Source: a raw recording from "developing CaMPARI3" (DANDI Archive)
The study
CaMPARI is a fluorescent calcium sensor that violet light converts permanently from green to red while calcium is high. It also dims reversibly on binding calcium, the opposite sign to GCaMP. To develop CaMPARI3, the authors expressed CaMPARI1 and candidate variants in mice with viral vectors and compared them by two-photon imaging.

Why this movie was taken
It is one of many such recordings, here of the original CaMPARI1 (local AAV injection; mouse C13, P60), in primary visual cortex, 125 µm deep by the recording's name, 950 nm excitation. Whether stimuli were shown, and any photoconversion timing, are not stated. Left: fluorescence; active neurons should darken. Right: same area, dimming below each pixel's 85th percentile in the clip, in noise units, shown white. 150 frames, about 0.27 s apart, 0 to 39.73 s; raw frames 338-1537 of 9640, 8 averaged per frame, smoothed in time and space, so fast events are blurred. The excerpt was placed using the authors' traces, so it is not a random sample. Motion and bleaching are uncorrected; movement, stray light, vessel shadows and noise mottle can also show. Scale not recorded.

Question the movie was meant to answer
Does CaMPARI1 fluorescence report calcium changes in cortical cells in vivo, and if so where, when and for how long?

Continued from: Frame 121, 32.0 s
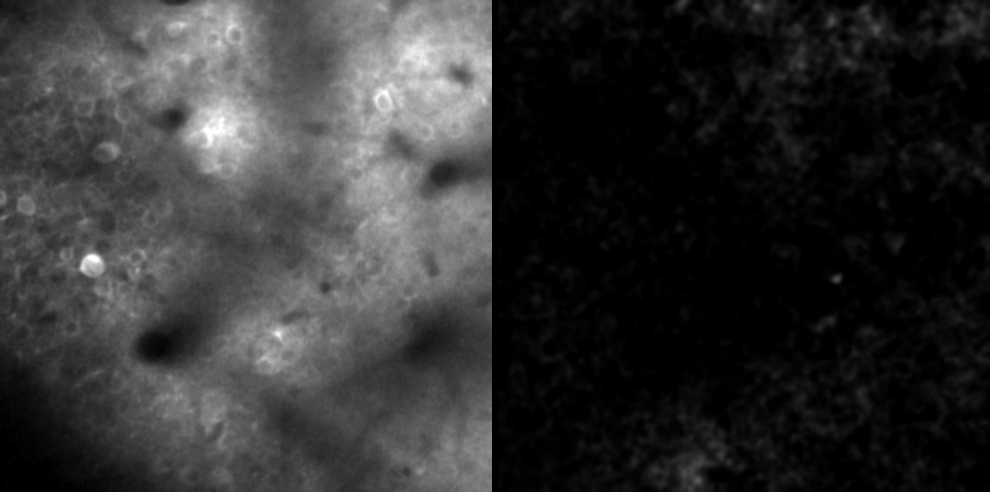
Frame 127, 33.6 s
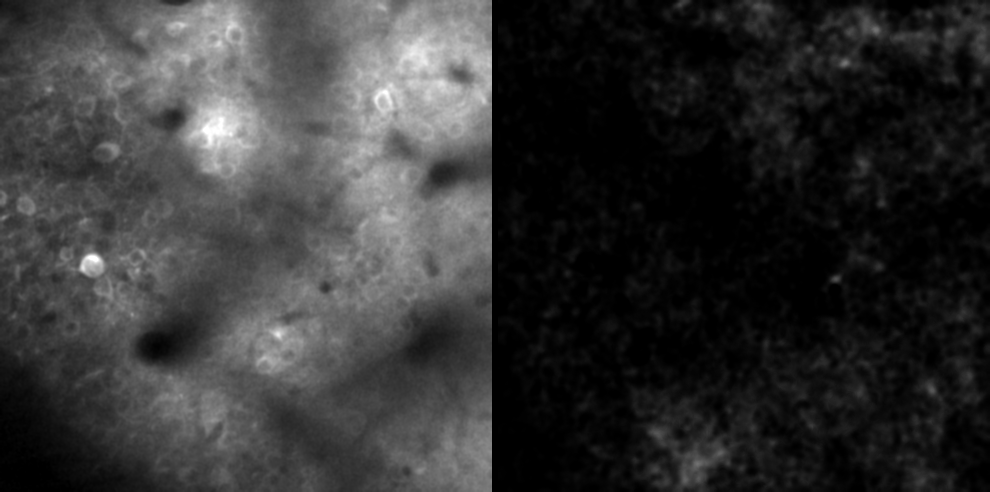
The neurons stay in a mostly low-calcium state from 32.0 to 33.6 s, apart from one compact site near the right edge of the upper tissue that begins to dim just after 33 s. What rises elsewhere is diffuse dimming, growing from about 32.5 s over the lower tissue and from about 33 s in the upper right. Weak, asynchronous activity in dendrites and axons could produce this, and in the earlier shared events such a rise came with clear somatic responses, which are mostly still missing here. A small depth change, changing blood volume or bleaching could also cause or add to it, and the frames do not separate these.

Two faint patches near the small persistent spot fade by about 33 s, leaving too little signal to call calcium transients. The spot itself stops strengthening and narrows, while a signal-free gap sharpens just below it. That weakens the case for an active process and favours slight displacement of a fine border.

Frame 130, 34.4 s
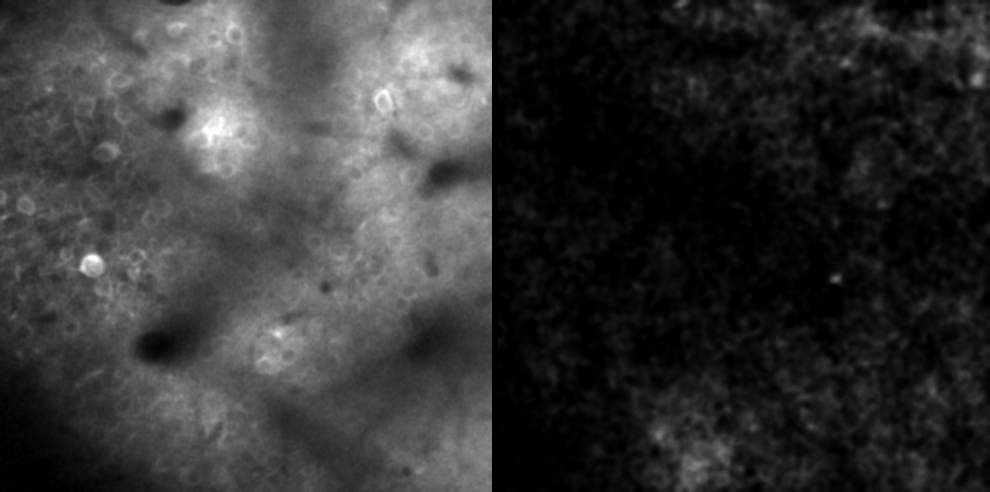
One cell near the right edge of the upper tissue is probably starting to respond, while most other somata stay in their low-calcium state. A compact, soma-sized site there starts to dim at about 33.2 s, is distinct by 33.9 s and strengthens in place to about 14% by 34.4 s, against about 5% around it. Growth this local would fit a private bout of firing that lets calcium in. However, the site lies close to the field edge beside a dark, signal-free strip, and no clear ring-shaped soma can be made out there, so a small tissue shift is not excluded; recovery in place would favour calcium.

Diffuse dimming persists in the lower tissue, where the site near the lower edge begins to dim again, and spreads slightly below the earlier upper-right pair, into a patch wider than one soma. Weak neuropil activity could cause the diffuse part, but a depth change or falling brightness remains at least as plausible. The small persistent spot strengthens slightly, with its gap still below it, so displacement remains its likelier cause.

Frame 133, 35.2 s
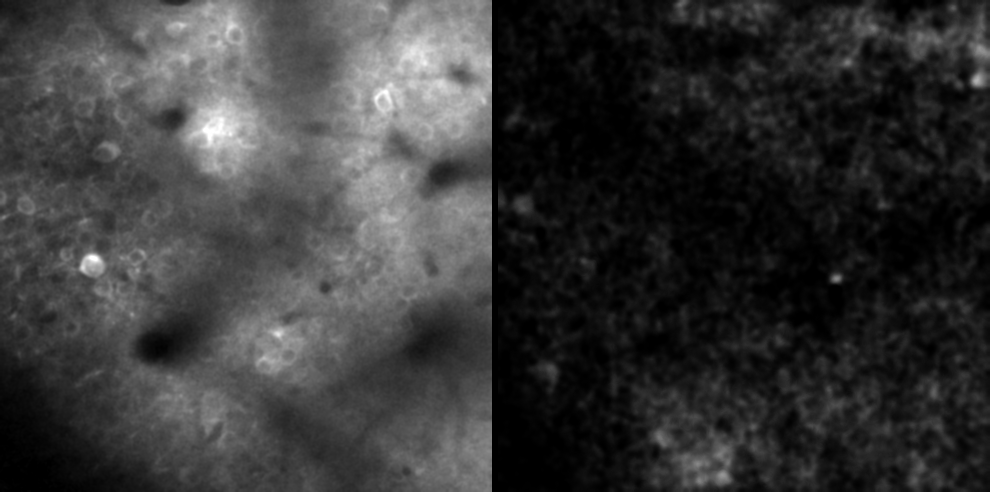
The cells of the earlier shared rises are starting to raise calcium again. The ring-shaped neuron near the left edge, already dim as the clip opened and again near 12.6 and 24.5 s, shows dimming that emerges at about 34.4 s and grows in place through 35.2 s. The site in the dim tissue well below the filled soma and the one near the lower edge, both active in the earlier rises, dim over the same second. Repeated return to the same cells after full recovery favours renewed firing over bleaching, and sideways shift is too small to explain it.

The rises are about 12 s apart. Visual stimulation is not stated for this recording, but gratings shown for 4 s with 8 s of gray are one protocol used with CaMPARI1 in mouse V1 [PMC9871923], and a recording in this dataset made during visual stimulation dims in the same 12 s rhythm. Stimulus drive is therefore likely.

The upper-right edge site peaks at about 35 s, but dimming also grows just above it and in a band across the upper tissue, so movement, falling brightness or neuropil activity may contribute. The small persistent spot is nearly unchanged.

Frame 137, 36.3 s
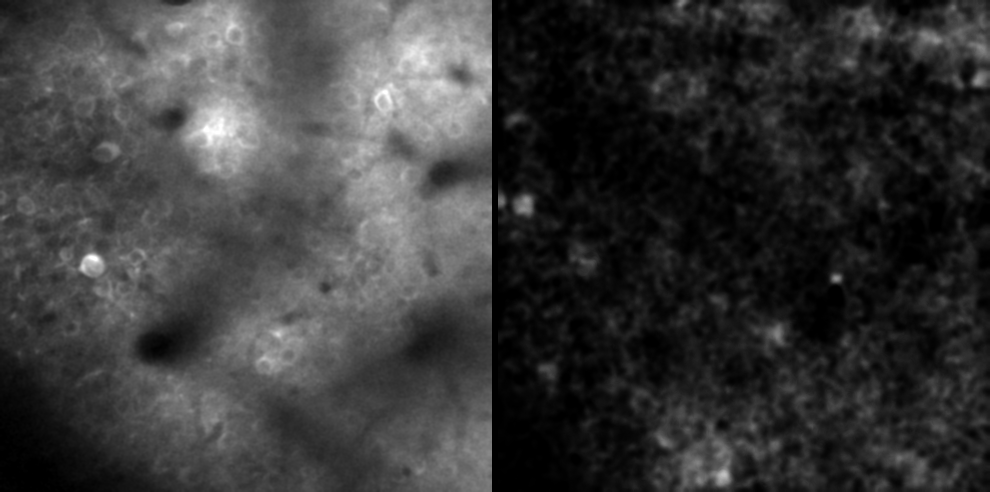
The ring-shaped neuron near the left edge is now in a clear renewed response. Its dimming stays compact and in place and is still growing, to about 18% at 36.3 s, with the site at the very edge joining it, as in their earlier responses. That repeated pairing suggests shared input.

At the upper edge of the lower ring-cell cluster, the strongly active neuron responds again. A soma-sized site emerges there at about 35.5 s and strengthens to about 13% by 36.3 s, within a fraction of a soma of its earlier responses and on the bright spot seen when it was quiet. The response is much weaker than its first two and similar in size to the one at about 25 s. Its steady growth in one place fits calcium entry, but recovery is not yet seen.

The upper-right edge site starts to recover in place from about 35.5 s, as a calcium transient would, although it reshapes beside a signal-free gap. Over the filled soma a broken patch appears inside the cell body. The cell has not moved sideways, so calcium or a change in depth remain possible. The site well below the filled soma does not grow further.

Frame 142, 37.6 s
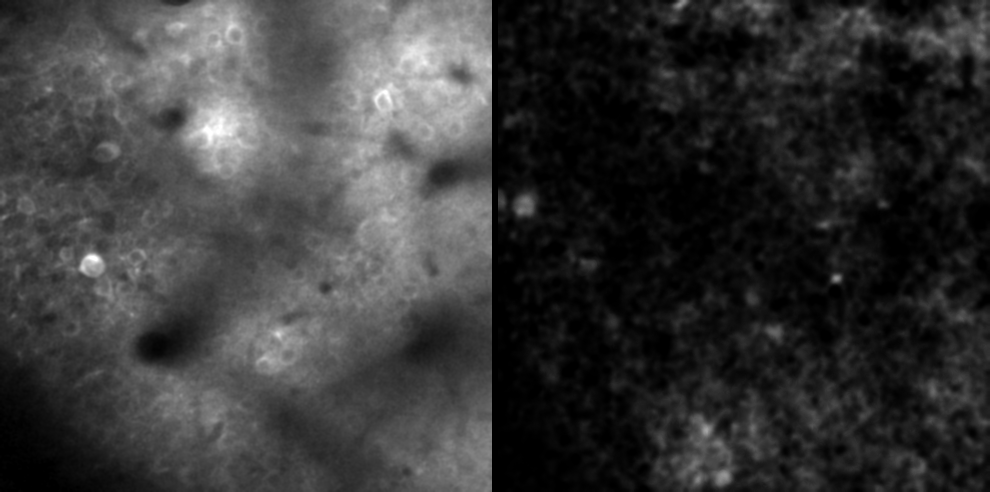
The shared rise crests at about 36.8 s and neurons begin to recover. The strongly active neuron, at the upper edge of the lower ring-cell cluster, dims most at about 36.8 s, by about 14%, and then eases to about 12% by 37.6 s without moving. The turn soon after its peak would fit a short burst of firing followed by calcium clearance, with slow sensor release delaying the return.

The ring-shaped neuron near the left edge also crests at about 36.8 s, at about 19%, and falls to about 16% by 37.6 s, while its partner at the very edge weakens too. Their matching onsets and peaks fit shared input.

The site well below the filled soma and the upper-right edge site also fade. The latter has now risen and recovered largely in place, which supports a cellular response there, although tissue settling may contribute to the joint fall. Over the filled soma, the patch shrinks to a short streak across the cell's interior. A similar short streak appears above the small persistent spot, too narrow for a soma.

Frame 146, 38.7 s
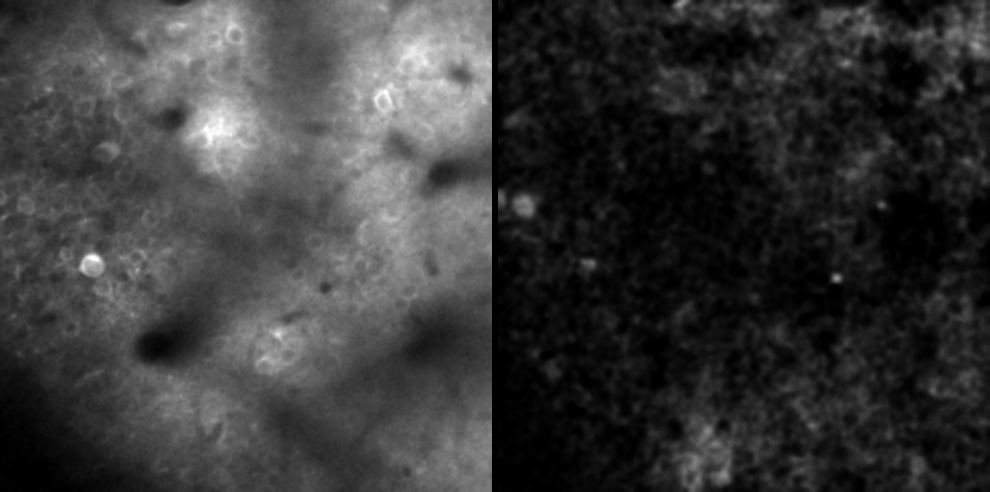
The ring-shaped neuron near the left edge still holds raised calcium, now about 4 s after its latest rise began. After the decline seen at 37.6 s its dimming settles at about 15 to 16% around 38 s and then holds in place through 38.7 s, and the partner at the very edge also persists. Continued firing probably balances calcium clearance, though slow sensor release could help.

The strongly active neuron, at the upper edge of the lower ring-cell cluster, keeps recovering, and its dimming has fallen to about 8% by 38.7 s, not far above its surroundings. A faint, soma-sized site just above the cluster also fades by 38.7 s, too weak to call a transient.

Dimming grows in the upper tissue as a patch wider than one soma beside a vessel shadow, so neuropil activity, changing blood volume or movement could explain it. The streak in the filled soma sharpens across the middle of the cell, whose interior dims more than its border. Since the soma does not shift sideways, displacement of its edge is an unlikely cause; calcium in its sensor-filled interior or a depth change fits better.

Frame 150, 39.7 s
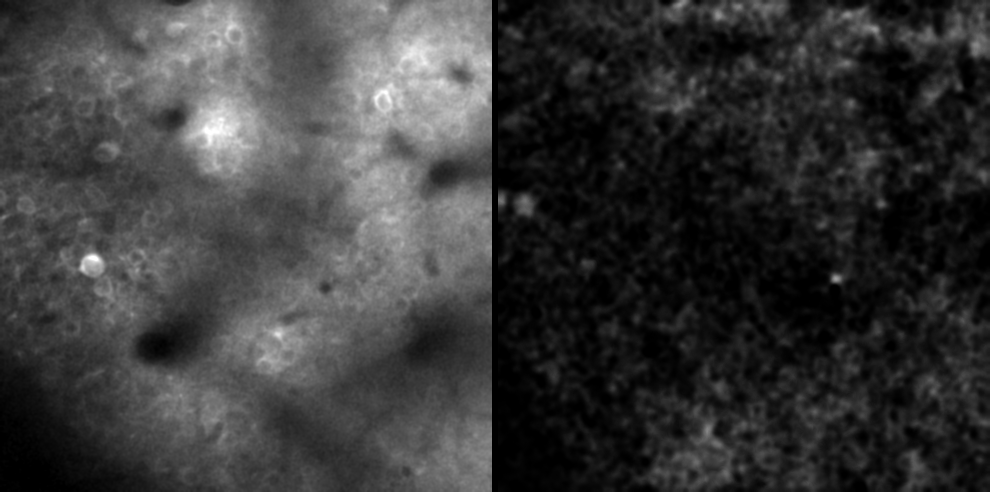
The ring-shaped neuron near the left edge keeps part of its latest response to the end of the clip. Its dimming eases only a little, from about 16% at 38.7 s to 14 to 15% at 39.7 s, while its surroundings ease as well, so its full recovery is not seen. Its partner at the very edge keeps its signal too.

The strongly active neuron is nearly back to the level of its surroundings. The streak within the filled soma weakens by 39.5 s, and since it lay over the cell's interior without sideways movement, calcium and a depth change both remain possible. Diffuse dimming becomes grainier and slightly stronger, including just above the bright upper cell cluster, but no new soma emerges. Weak neuropil activity could contribute, as could bleaching, depth drift or poorer smoothing at the clip's end. The small persistent spot keeps its gap and never recovers.

Overall, CaMPARI1 probably reports somatic calcium here: individual cells dimmed and recovered in place over about one to several seconds, and many returned together about every 12 s, as recurring drive would produce. Weak, diffuse signals remain ambiguous without motion correction.

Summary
Cortical neurons expressing CaMPARI1 should darken as firing lets calcium in, then brighten as calcium is cleared and leaves the sensor. Here a mostly quiet population shows cell-sized episodes of dimming, many of them shared and about 12 s apart. A strongly active neuron beside the lower ring-cell cluster is already dim at 0 s, by about 29%, and recovers over several seconds. From about 9 s it dims again along with many other somata, peaking near 12.7 s, and these cells then recover at different rates. It has lost about half of its peak dip by 14.9 s and nearly all by 19.5 s. Smaller shared rises peak near 25 and 36.8 s and include many of the same cells, the strongly active neuron weakly. A ring-shaped neuron near the left edge takes part in all of them, is also dim at the start, and has only partly recovered at 39.7 s. Other responses fall outside this pattern: a neuron in the upper right dims alone at 20.0 s, is joined by a neighbour from about 22 s, and both largely recover by about 27.5 s; an upper-right corner site peaks at 27.7 s, and two cells respond briefly near 29.5 s. Diffuse dimming grows late, with uncertain cause.

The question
Partly. CaMPARI1 probably reports somatic calcium: single somata dim and recover in place, by roughly 10 to 30% and mostly over one to several seconds, while neighbours do otherwise. The best evidence is the isolated upper-right ring at 21.9 s, gone by 34.4 s when its soma is visible, and the left-edge neuron, darker at 12.0 s than at 21.9 s. The strongly active neuron, dim at 0 and 12.0 s, shows a bright spot at its site at 21.9 s. Sideways displacement stays far smaller than a soma throughout, so it cannot explain these signals, but depth changes and blood volume are not measured. Without an independent activity measure, the filled soma, the small persistent spot and the diffuse signals at 34.4 and 39.7 s remain ambiguous. Photoconversion is not tested, and smoothing limits timing and hides brief events.

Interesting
1. The shared dimming crests near 0.8, 12.7, 25 and 36.8 s in many of the same cells. Periodic visual stimulation is a likely cause: gratings shown for 4 s with 8 s of gray are one protocol used with CaMPARI1 in mouse V1 [PMC9871923], and a recording in this dataset made during visual stimulation dims every 12 s at the same phase from its start. Moderately sure, since this file states no stimulus and a slow vascular or brain-state rhythm could look similar. Test against stimulus times across all 9640 frames.

2. The ring-shaped left-edge neuron and a site at the very edge dim together each time, whereas the strongly active neuron responds strongly to the first two events and weakly to the last two. Different stimulus preferences, such as direction tuning, could explain this. Low confidence, with four events. Test by sorting responses by stimulus direction.

3. The strongly active neuron takes more than 3 s to lose half its first dip but about 2 s for its second, whose tail fades at about the release rate of purified CaMPARI1, 0.29 per second [PMC6202339]. Sensor release may set the fastest recovery, with continued firing prolonging the first. Moderately sure, although the first onset is unseen. Test with simultaneous cell-attached recording and unsmoothed traces.

